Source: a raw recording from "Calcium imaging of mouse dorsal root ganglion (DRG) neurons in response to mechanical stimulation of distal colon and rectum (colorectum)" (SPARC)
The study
The authors remove the mouse colorectum with its spinal nerves and T12 to S1 DRGs, keep them in 32–34°C Krebs solution, stimulate the colorectum mechanically and then chemically, and map which DRG neurons respond.

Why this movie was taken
It is one of many recordings, made across ganglia, mice and stimuli and not chosen for its content. It shows the L2 DRG of mouse 20200414 (female, 17.5 weeks, zymosan group). VGLUT2 sensory neurons express the calcium sensor GCaMP6f (brighter when calcium rises). Widefield. The stimulus, inferred from the file name, is probably graded colorectal distension (15 to 60 mmHg); onset times are not recorded. Top panel: fluorescence as deposited, reduced in size. Bottom panel: same field, aligned, each spot's rise over its baseline relative to its surroundings (black none, white 4%), lightly smoothed; it hides field-wide changes, and movement, focus shifts, debris or dust can light it up. 175 frames, one in 12 of 2100, over about 35 s (timing taken from this mouse's other recordings), so brief events may be missed. Scale unknown. Only a small share of a ganglion's neurons serve the colon.

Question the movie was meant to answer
Do any neurons in this ganglion change their calcium signal during the stimulus, and if so where and when?

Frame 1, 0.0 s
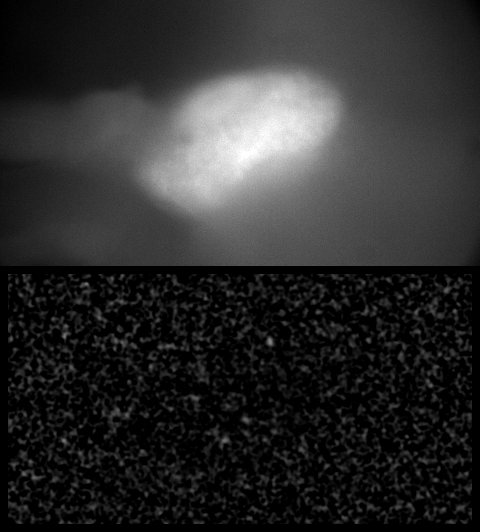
The L2 dorsal root ganglion holds the cell bodies of sensory neurons, each sending one axon branch to peripheral tissue and another toward the spinal cord. Here the VGLUT2 neurons carry GCaMP6f, and their pooled resting fluorescence makes the ganglion a glowing oval, with a much dimmer strand leaving one end that is probably its nerve or root. Single somata blur together because widefield collects light from many overlapping cells.

In colonic afferents generally, stretch of the gut wall opens mechanosensitive channels in the endings, and spikes travel up the axon to the ganglion. Spikes reaching the soma open voltage-gated calcium channels, so GCaMP6f brightens within a fraction of a second and fades more slowly as calcium is cleared. Graded distension, if that is the stimulus, would test which neurons serve the colon and at what pressure they fire; zymosan, used to model colonic irritation, may have made them more sensitive. At L2 I would expect few responders.

For now the ganglion looks close to rest. A few faint, cell-sized rises lie within or at the edge of the ganglion, but they barely exceed the speckle, which also covers areas without neurons. Weak spontaneous activity is possible, yet one frame cannot separate it from noise.

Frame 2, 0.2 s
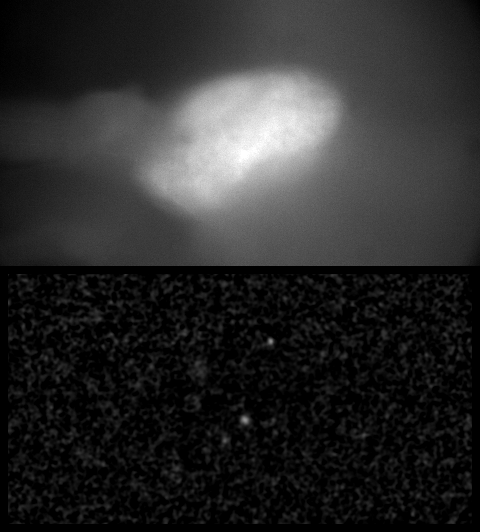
Two, perhaps three, neurons in the ganglion now look as if their calcium is above baseline. The clearest lies beside the ganglion's brightest resting patch, near its indented margin, and it has brightened since the first frame. A second, at the opposite edge, is about as bright or slightly brighter, and a fainter one sits close to the first. All three occupy the same places as the faint rises noted earlier while the surrounding speckle has changed, so I now think those rises were more than noise.

A compact, soma-sized rise within 0.2 s fits a few spikes opening calcium channels in single neurons, while the rest of the ganglion stays quiet. Since they were already faintly up at the start, ongoing firing is as likely as a response to distension, whose onset is unknown. A slight shift or refocus could also light spots at a bright patch or edge; a fast rise with slow decay would favour calcium.

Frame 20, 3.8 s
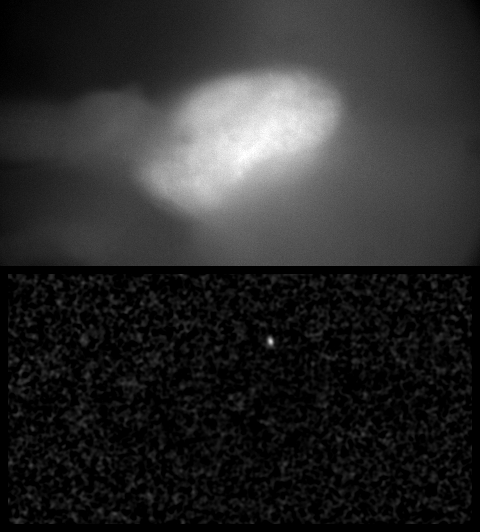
The neuron at the indented margin has probably stopped firing and cleared its calcium. Its signal peaked near 1.0 s, dipped at 1.6 s, peaked again near 2.1 s, then sank over about 1.5 s and was lost in the speckle by 3.6 s. Two humps and a fall suit two short volleys of spikes, followed by pumps and exchangers removing calcium while GCaMP6f releases its own. These rises are only about 2 to 3% of the local glow, so the bright patch beside this cell is mostly resting fluorescence. The fainter neighbour has also faded, but it was too weak to call a response.

The spot at the opposite edge instead brightened gradually, by about half, and is now the only clear rise. Sustained firing could do this, but so slow a climb in a spot smaller than the margin soma also fits refocus or a particle on the ganglion. The ganglion did not slide measurably in this interval, so displacement explains neither change. Nothing shows recruitment of further neurons, so a distension response remains unproven.

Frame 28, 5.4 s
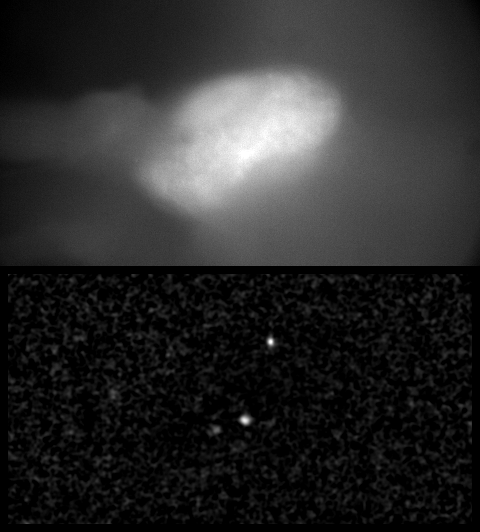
The neuron at the indented margin has probably fired again. Its calcium signal was lost in the speckle until about 4.2 s, climbed slowly to 4.8 s and then steeply to a peak near 5.4 s, about 3% above its surroundings. A climb mostly within half a second, much steeper than its earlier fall, fits a burst of spikes letting calcium in faster than the soma can clear it.

Two other somata rose in this interval. One deeper in the ganglion, toward the strand, showed a brief weak rise that peaked near 4.2 s, while the margin neuron was silent. Another, between the margin neuron and the strand, lit up at 5.2 to 5.4 s together with the margin neuron; it lies apart from the faint neighbour seen at the start, so it is a different cell. Two nearby afferents could share a drive, but the ganglion did not slide while they rose, so a shared displacement does not explain them. Repeated firing could be spontaneous or a response to distension.

The spot at the opposite edge brightened further with no decay, so refocus or an attached particle remains plausible there. Most of the ganglion stays quiet.

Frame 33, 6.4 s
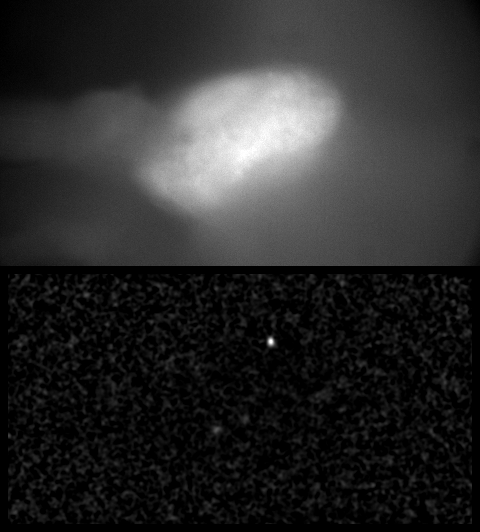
The neuron at the indented margin has ended its second episode: its calcium signal held near its peak until about 5.6 s, fell steeply and is almost lost in the speckle now. The simplest reading is that a brief burst stopped and the calcium was cleared. A fall within a second is not too fast for this, since GCaMP6f in mouse DRG somata can follow single spikes at up to 4 Hz (PMC6513768), and most of it came before the ganglion moved.

The neighbour between this neuron and the strand did not follow it. It dipped at 5.6 s and rose again to a second peak at 6.0 to 6.2 s while the margin neuron was fading, and is only now dimming. Two peaks about 0.8 s apart, out of step with the margin neuron, suggest a second neuron with its own timing.

From about 6.3 s the whole ganglion slides by roughly a tenth of a soma's width. In distension recordings the tissue slides like this at nearly the same time, and in shear recordings of this ganglion it does not, so the colon has probably just been distended and is tugging on its nerve. Both neurons fired before that.

The opposite-edge spot stays bright with no decay, and no further neurons join in.

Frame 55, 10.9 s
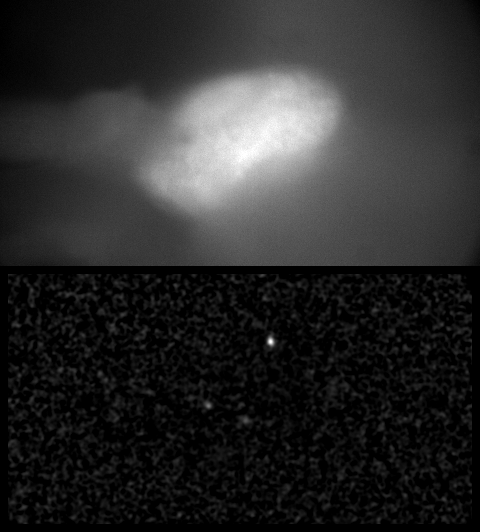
The neuron at the indented margin has probably fired twice more: its calcium signal was lost by 6.8 s, peaked near 8.0 s, sank with a small shoulder near 9.2 s, was gone by 9.7 s, and made a weaker rise that peaked at 10.7 s and is now falling. Each episode is brief and ends in clearance, which fits short bursts more than one sustained response to a held pressure.

The soma deeper in the ganglion, toward the strand, also fired twice. It peaked near 7.6 s, just before the margin neuron, and again near 10.7 s, when it was the stronger of the two. A third, weaker rise peaked at 8.0 s at the place of the faint neighbour seen at the start.

The ganglion was held displaced from about 6.3 to 10.6 s and is now slipping back, probably the first distension step and its release. The cells rose and fell while the tissue was held still, and the last rises began before it slipped, so sliding alone explains them poorly. A broad, grainy patch on the strand near 8.6 s is too diffuse to be a soma in focus.

The opposite-edge spot stays lit without decay, increasingly unlike burst firing. Most neurons remain quiet. Since the same cells fired before the tissue moved, a distension response is unproven.

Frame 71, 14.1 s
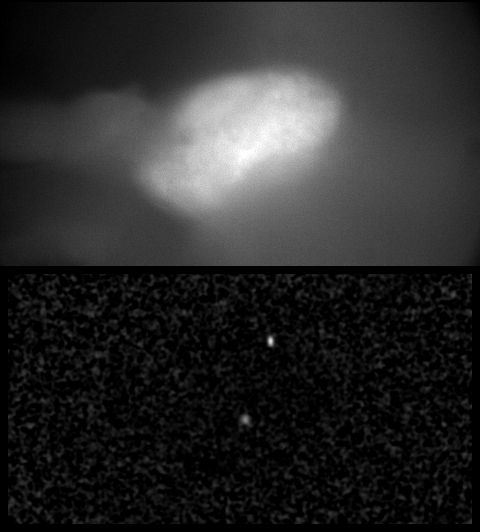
The neuron at the indented margin is probably firing again: its calcium signal was lost by 11.3 s apart from a trace near 11.7 s, reappeared at 12.9 s, paused near 13.6 s and reached a clear, soma-sized rise by 14.1 s. This stepped climb of about a second suits spikes spread over time more than one tight burst. Its main episodes since 5 s are now roughly 3 s apart, which could be spontaneous bursting or some rhythmic drive.

The neuron nearer the strand faded by 11.5 s and rose again at 12.3 to 12.5 s, while the margin neuron was silent. The weak source beside the margin neuron peaked at 13.1 s and faded as that cell brightened. These offset timings favour separate neurons over one shared shift.

The ganglion slid again from about 12.6 s, a little further than the first time, and is being held there, probably a second, higher distension step. The strand-side neuron began to rise before that slide; the margin neuron and its neighbour rose during it, so distension or displacement may have contributed to theirs.

The opposite-edge spot stays lit, and no broader recruitment accompanies the step.

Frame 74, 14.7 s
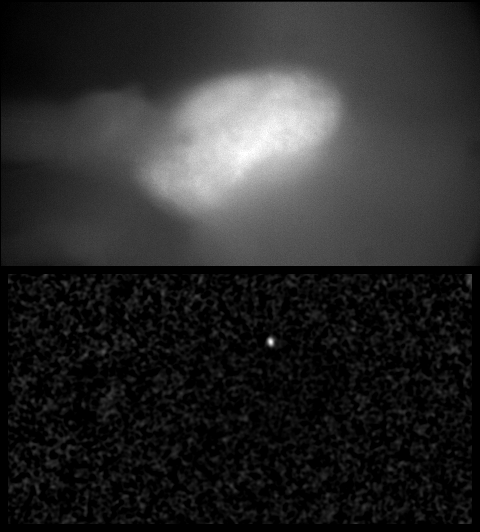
The neuron at the indented margin has ended another rise. Its calcium signal was already weaker at 14.3 s and close to the speckle by 14.5 s, a faster fall than its stepped climb. That does not rule out clearance of calcium, because GCaMP6f in mouse DRG somata recovers fast enough to separate spikes at up to 4 Hz (PMC6513768). A few spikes that stop abruptly would look like this.

Movement explains the fall poorly: the ganglion stayed at its displaced position throughout, probably held there by the second distension step, and its texture kept the same sharpness. The neuron therefore fell silent while the presumed stimulus continued, which does not suit a tonic response to held stretch.

A faint, broad patch on the strand is reappearing, with no sharp outline to mark a soma. The opposite-edge spot persists and has kept its place on the ganglion while the tissue moved across the field, so it is probably attached to the tissue. No other neuron clearly responded.

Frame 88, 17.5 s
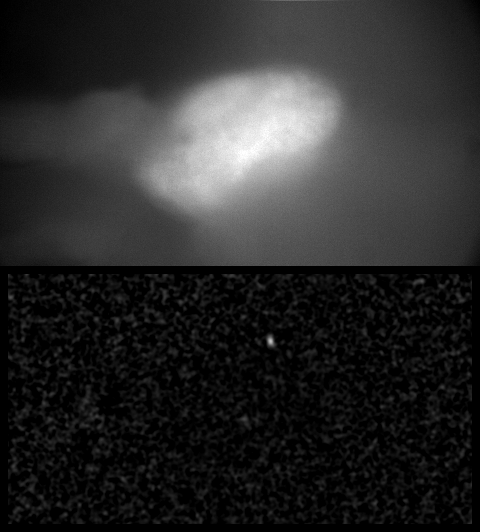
The neuron at the indented margin gave another brief, weaker rise. It kept a trace near 15 s, was silent by 15.7 s, showed faintly again from 16.1 s, was clearest at 17.1 s and is fading now. This peak again comes about 3 s after the last clear one, so the rough rhythm persists.

The ganglion was held steady in its displaced position until about 17.2 s, so no cyclic sliding carried this soma in and out of view; weak, irregular firing is the simpler reading. The tissue then began slipping back, probably as the second distension step was released, and the rise came late in that step, not at its start.

The strand's broad patch was strongest near 15 s and is faintly back now. It comes and goes while the tissue is still, so sliding alone does not explain it either, but it is too diffuse to assign to neurons.

The opposite-edge spot dips briefly as the tissue slips back, which fits a source partly sensitive to position. No further neurons are recruited, so nothing yet resembles a graded distension response.

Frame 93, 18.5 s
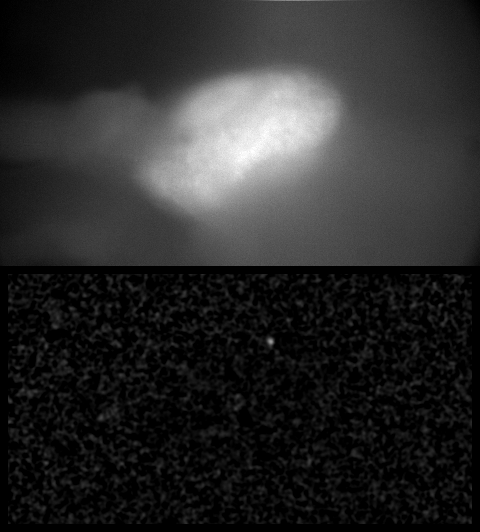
The neuron at the indented margin made one more small rise near 17.9 s and then fell silent, its signal lost by about 18.2 s. A fainter patch appeared beside it, deeper in the ganglion, from 18.1 s, but it is too close to noise to call a response.

The strand's faint patch does not behave like calcium in a soma or axon bundle. It stayed roughly in place until 18.3 s, then faded and changed position, while another faint patch emerged over tissue-free background above the strand. Axonal calcium could not light that background, so out-of-focus debris or noise is likelier.

The opposite-edge spot dimmed by about a third from 17.7 s. The ganglion had slipped most of the way back by then and stayed still while the spot dimmed, so sliding is not the cause. Slow clearance in a neuron that has stopped firing, or a slow loss of focus, would both fit. No neurons were clearly recruited, in what is probably the pause between two distension steps.

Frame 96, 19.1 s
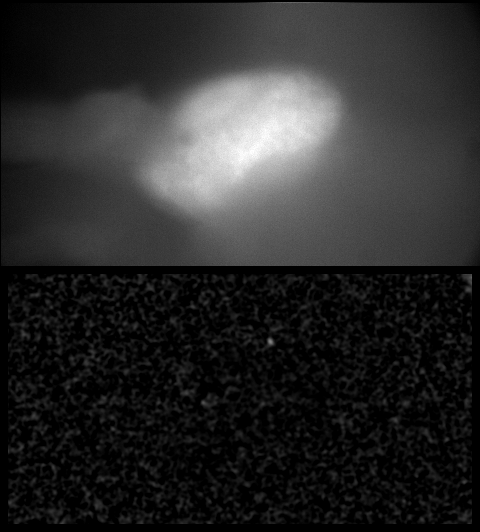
The ganglion stays essentially quiet, with no neuron showing a convincing calcium rise. The neuron at the indented margin remains silent, and the faint patch beside it is lost in the speckle by about 18.9 s, too brief and weak to be called firing. The patches on the strand and over the background above it also fade, so they give no sign of spikes travelling along axons.

One faint, soma-sized rise appears within the ganglion, toward the strand, only at 19.1 s. It sits at the place of the neuron that was active there earlier, so it may be a weak spike response, but it arrives just as the tissue slides again, probably the start of a third distension step, and displacement could explain it equally well.

The opposite-edge spot holds steady through 18.9 s and then dims further with that slide. Because it had already dimmed while the tissue was still, position can be only part of the reason. Nothing resembles recruitment by distension.

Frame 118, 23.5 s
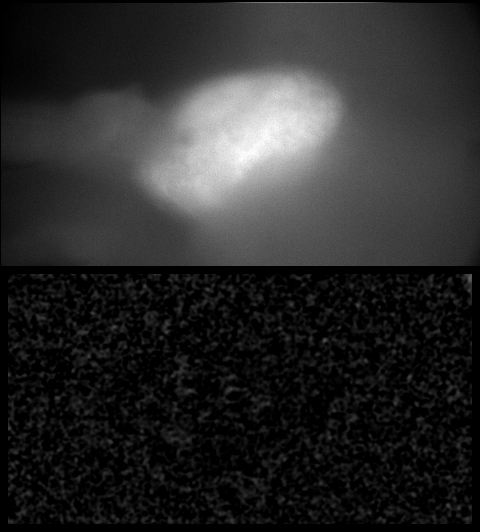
The ganglion has become quieter: the longest-lasting rise, at the edge opposite the indented margin, weakened by 19.9 s, was lost in the speckle by about 20.7 s and has not returned. Its fade took about three seconds and began before the latest slide of the tissue, so slow clearance in a neuron that stopped firing, a slow refocus or a particle leaving all remain possible.

The neuron at the indented margin is not silent. It made two weak, soma-sized rises, near 20.3 and 22.1 s, each lasting well under a second. They are fainter than its earlier ones but stand above the speckle at its own place. The ganglion is held in its most displaced position yet throughout, probably a third, stronger distension step, so a graded response should have made this neuron brighter, not dimmer.

A broad patch at the ganglion's border with the strand was strongest at 22.1 s. Thin arcs deeper inside persist while the tissue is displaced; they are probably dust on the optics lying over tissue that has slid beneath it, not somata. No neuron is convincingly recruited by distension.

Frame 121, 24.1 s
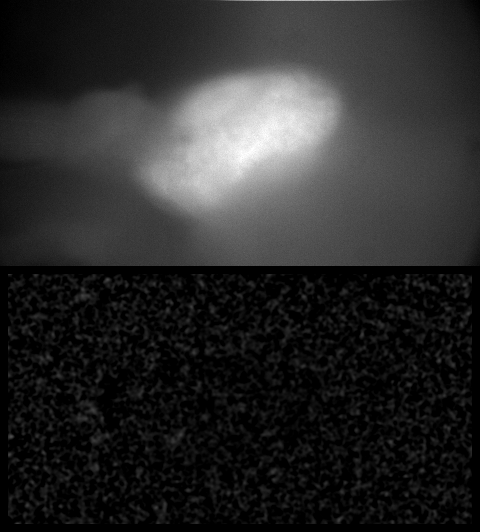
The ganglion remains quiet, with no neuron showing a calcium rise that stands clear of the noise. The neuron at the indented margin and the source at the opposite edge both stay silent, so neither is firing enough to detect here.

The tissue slips most of the way back from about 23.6 s, probably as the third distension step is released, and no neuron fires at the release. The thin arcs deeper in the ganglion break up and are lost by 23.9 s as it does so, as expected of dust on the optics. The opposite-edge source stays dark although the ganglion is nearly back where that source used to shine, so a simple sideways displacement does not explain its loss.

The strand's faint patch returned from 23.9 s next to a darker hollow. A brightening paired with a dimming suits tissue sliding or refocusing better than calcium entering axons, and another faint patch over the tissue-free background cannot be neuronal.

A weak, broad spot in the ganglion's end nearest the strand, seen at 23.5 s, is faintly there again at 24.1 s, but it is too close to noise to call firing.

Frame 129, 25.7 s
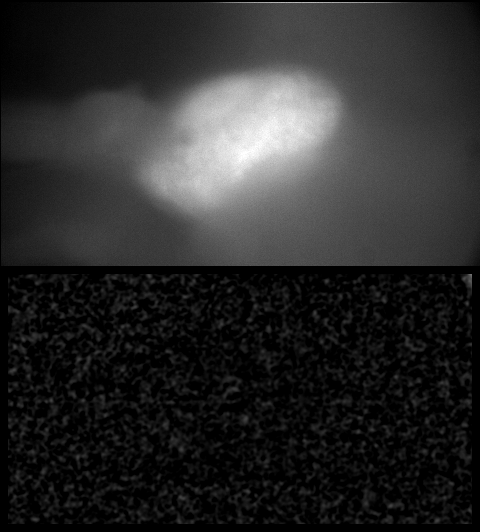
The ganglion stays largely quiet, and the one candidate for neuronal calcium fades. The weak spot in the end nearest the strand held its place through 24.7 s, waned by 24.9 s and was lost in the speckle by 25.1 s. Staying put for over half a second makes it a little more than the noise I took it for, and a gradual fade suits a soma clearing calcium after a few spikes. It is still too faint and broad to call firing, and only a trace shows near there at 25.7 s.

The ganglion then slides again between 25.3 and 25.7 s, probably at the start of a fourth distension step. The thin arcs return with that slide, as dust on the optics would, and the strand's patch flickers at 25.3 to 25.5 s only, too briefly for sustained axonal calcium.

The neuron at the indented margin has begun to brighten at its old place, from 25.3 s to a small but distinct rise at 25.7 s. It comes with the slide, so a response to distension, renewed spontaneous firing and displacement are all possible. Other neurons show no recruitment.

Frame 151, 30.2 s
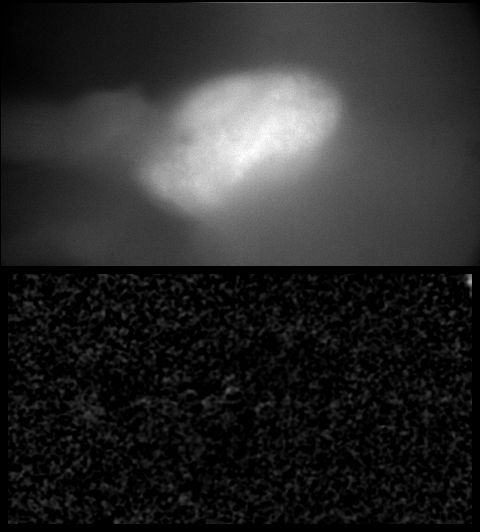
Two neurons have probably fired, in turn, in an otherwise quiet ganglion. The neuron at the indented margin completed a clear rise that peaked at 26.1 s and was gone by 26.8 s. A second soma, between that neuron and the strand, then lit up from 27.4 s, peaked at 27.8 s, more than 3% above its surroundings, and was gone by about 28.6 s; it lies where the neighbour fired twice near 5 to 6 s. By 28.6 s the margin neuron was bright again, and it was lost by 29.4 s.

Each rise fits a short volley of spikes letting calcium into one soma. Clearance within 0.8 s is not too quick, since GCaMP6f in mouse DRG somata can follow single spikes at up to 4 Hz (PMC6513768). The ganglion stayed displaced throughout, as if by a fourth distension step, while the rises came and went, so displacement explains them poorly.

The thin arcs deeper in the ganglion persist with the displacement and are probably dust on the optics. The strand's diffuse patch is back without either neuron active. Brief, staggered events suggest sparse firing, not recruitment sustained through a distension step.

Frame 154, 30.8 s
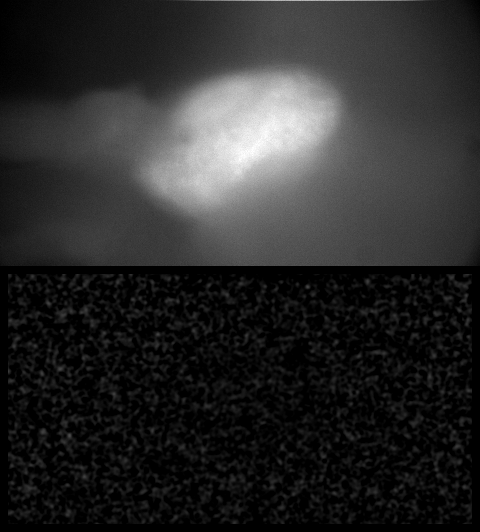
The ganglion is quiet again, with neither of the two neurons that fired during this displacement showing calcium above the speckle, so their brief events were not the start of a sustained or growing response. The soma nearer the strand shows at most a faint rise from 30.2 s, too weak alone to call firing.

The tissue slides back toward its resting position at about 30.6 s, probably as the fourth distension step is released. The thin arcs deeper in the ganglion and a bright spot in a tissue-free corner vanish at that moment, as dust and field-edge effects would. The diffuse patch on the strand weakens over the same frames, which argues against spikes travelling along the strand. No burst of calcium follows the release.

A faint, broad patch at the ganglion's margin opposite the indentation showed only at 30.4 s, during this slide, and is too weak and brief to call firing. Distension has still visibly recruited no neurons.

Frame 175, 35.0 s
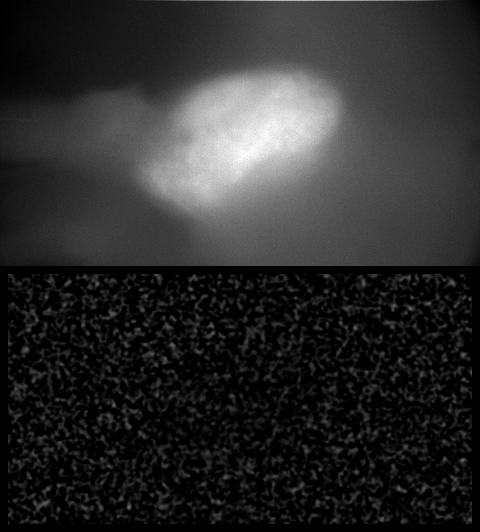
Two neurons probably fired again, with partly overlapping timing, and the ganglion ends quiet. The soma nearer the strand, the one seen at 10.7 and 12.4 s and not the one active at 27.8 s, rose weakly near 31.0 s and from 32.2 to 33.0 s, sank by 33.4 s, then made its strongest rise at 34.0 to 34.2 s. The margin neuron lit up in that gap, peaked at 33.6 to 34.0 s and was still faintly raised at 34.2 s. Fixed places and different timing fit separate cells receiving brief volleys of spikes. Both are close to the speckle at 35.0 s, though coarser noise there could hide a weak remnant.

The ganglion barely moved after about 31.5 s, so these rises came without displacement and probably after the last distension step. The strand's diffuse patch was strongest at 32.0 s and gone by 34.2 s, again unrelated to either soma.

Over the recording, three somata are credible, intermittently active neurons. They fired before, during and after four episodes of tissue displacement that probably mark the distension steps, so their activity looks mainly spontaneous. No broad or graded recruitment appeared.

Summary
The L2 ganglion houses sensory somata whose peripheral axons may reach the colon. In such afferents generally, stretch triggers spikes, spikes admit calcium into the soma, and GCaMP6f brightens until calcium is cleared. Here most neurons stayed near rest throughout.

Three somata were intermittently active. The margin neuron was raised from the start until about 3 s and rose again near 5.4, 8.0, 10.7, 14.1, 17.1, 26.1, 28.7 and 33.8 s, with weak rises near 20.3 and 22.1 s. A soma between it and the strand fired at 5.3, 6.1 and 27.8 s. One nearer the strand rose near 4.2, 7.6, 10.7, 12.4, 33.0 and 34.2 s. A fourth, weaker site rose at the start and near 8.0 and 13.1 s. These rises of about 1 to 4%, mostly lasting a second or two or less, fit short spike volleys, and GCaMP6f in DRG somata is fast enough to show them (PMC6513768).

The ganglion slid and held four times, at about 6.3 to 10.8, 12.6 to 17.4, 19.0 to 23.8 and 25.4 to 30.5 s, further in the later steps. Other distension recordings show the same pattern and shear recordings of this ganglion do not, so these are probably the four 5-s pressure steps.

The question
Yes, but not clearly because of the stimulus. Three neurons changed their calcium signal, most clearly at 5.4, 6.1, 10.7, 14.1, 27.8, 28.7 and 34.2 s. They fired before the first presumed step and after the last, and none rose with step number: the margin neuron's mean signal was highest before the first step and weakest in the third. The three sites also fire in the shear recording of this ganglion. After 6 s the margin neuron was more active during the presumed steps than between them, a weak hint of modulation. The brightest spot, at the opposite edge, was lit before the first step, faded between about 17.7 and 20.7 s and ignored the later steps; I cannot confirm that it is neuronal. No broad or stepwise recruitment appeared, though weak, brief or hidden responses cannot be excluded. The step times are inferred from tissue movement, not recorded.

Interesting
The three somata fire repeatedly without a consistent link to the presumed steps. Ongoing firing after zymosan is a natural guess, since spontaneous activity in DRG neurons is imaged in inflammatory pain models (PMC11017743), but this movie has no untreated comparison. Confidence that they are neurons is high; that the firing is spontaneous, moderate. Recordings without stimulation, in zymosan and saline mice, and blocking spikes between colon and ganglion would test this.

The margin neuron's main peaks came roughly every 3 s between 5 and 17 s, then became irregular. The tissue does not move at that rhythm, so cyclic refocusing is unlikely, but confidence in a true rhythm is low. A longer full-rate trace would settle it.

The opposite-edge source stayed raised for over 15 s. It is smaller than the somata, kept its place on the moving ganglion, and did not return when the tissue slid back, so it is neither dust on the optics nor a simple displacement. Tonic firing, an attached particle or slow refocus could explain it; confidence in a neuronal origin is low. A focal stack and nerve stimulation would show whether a soma lies there and responds.

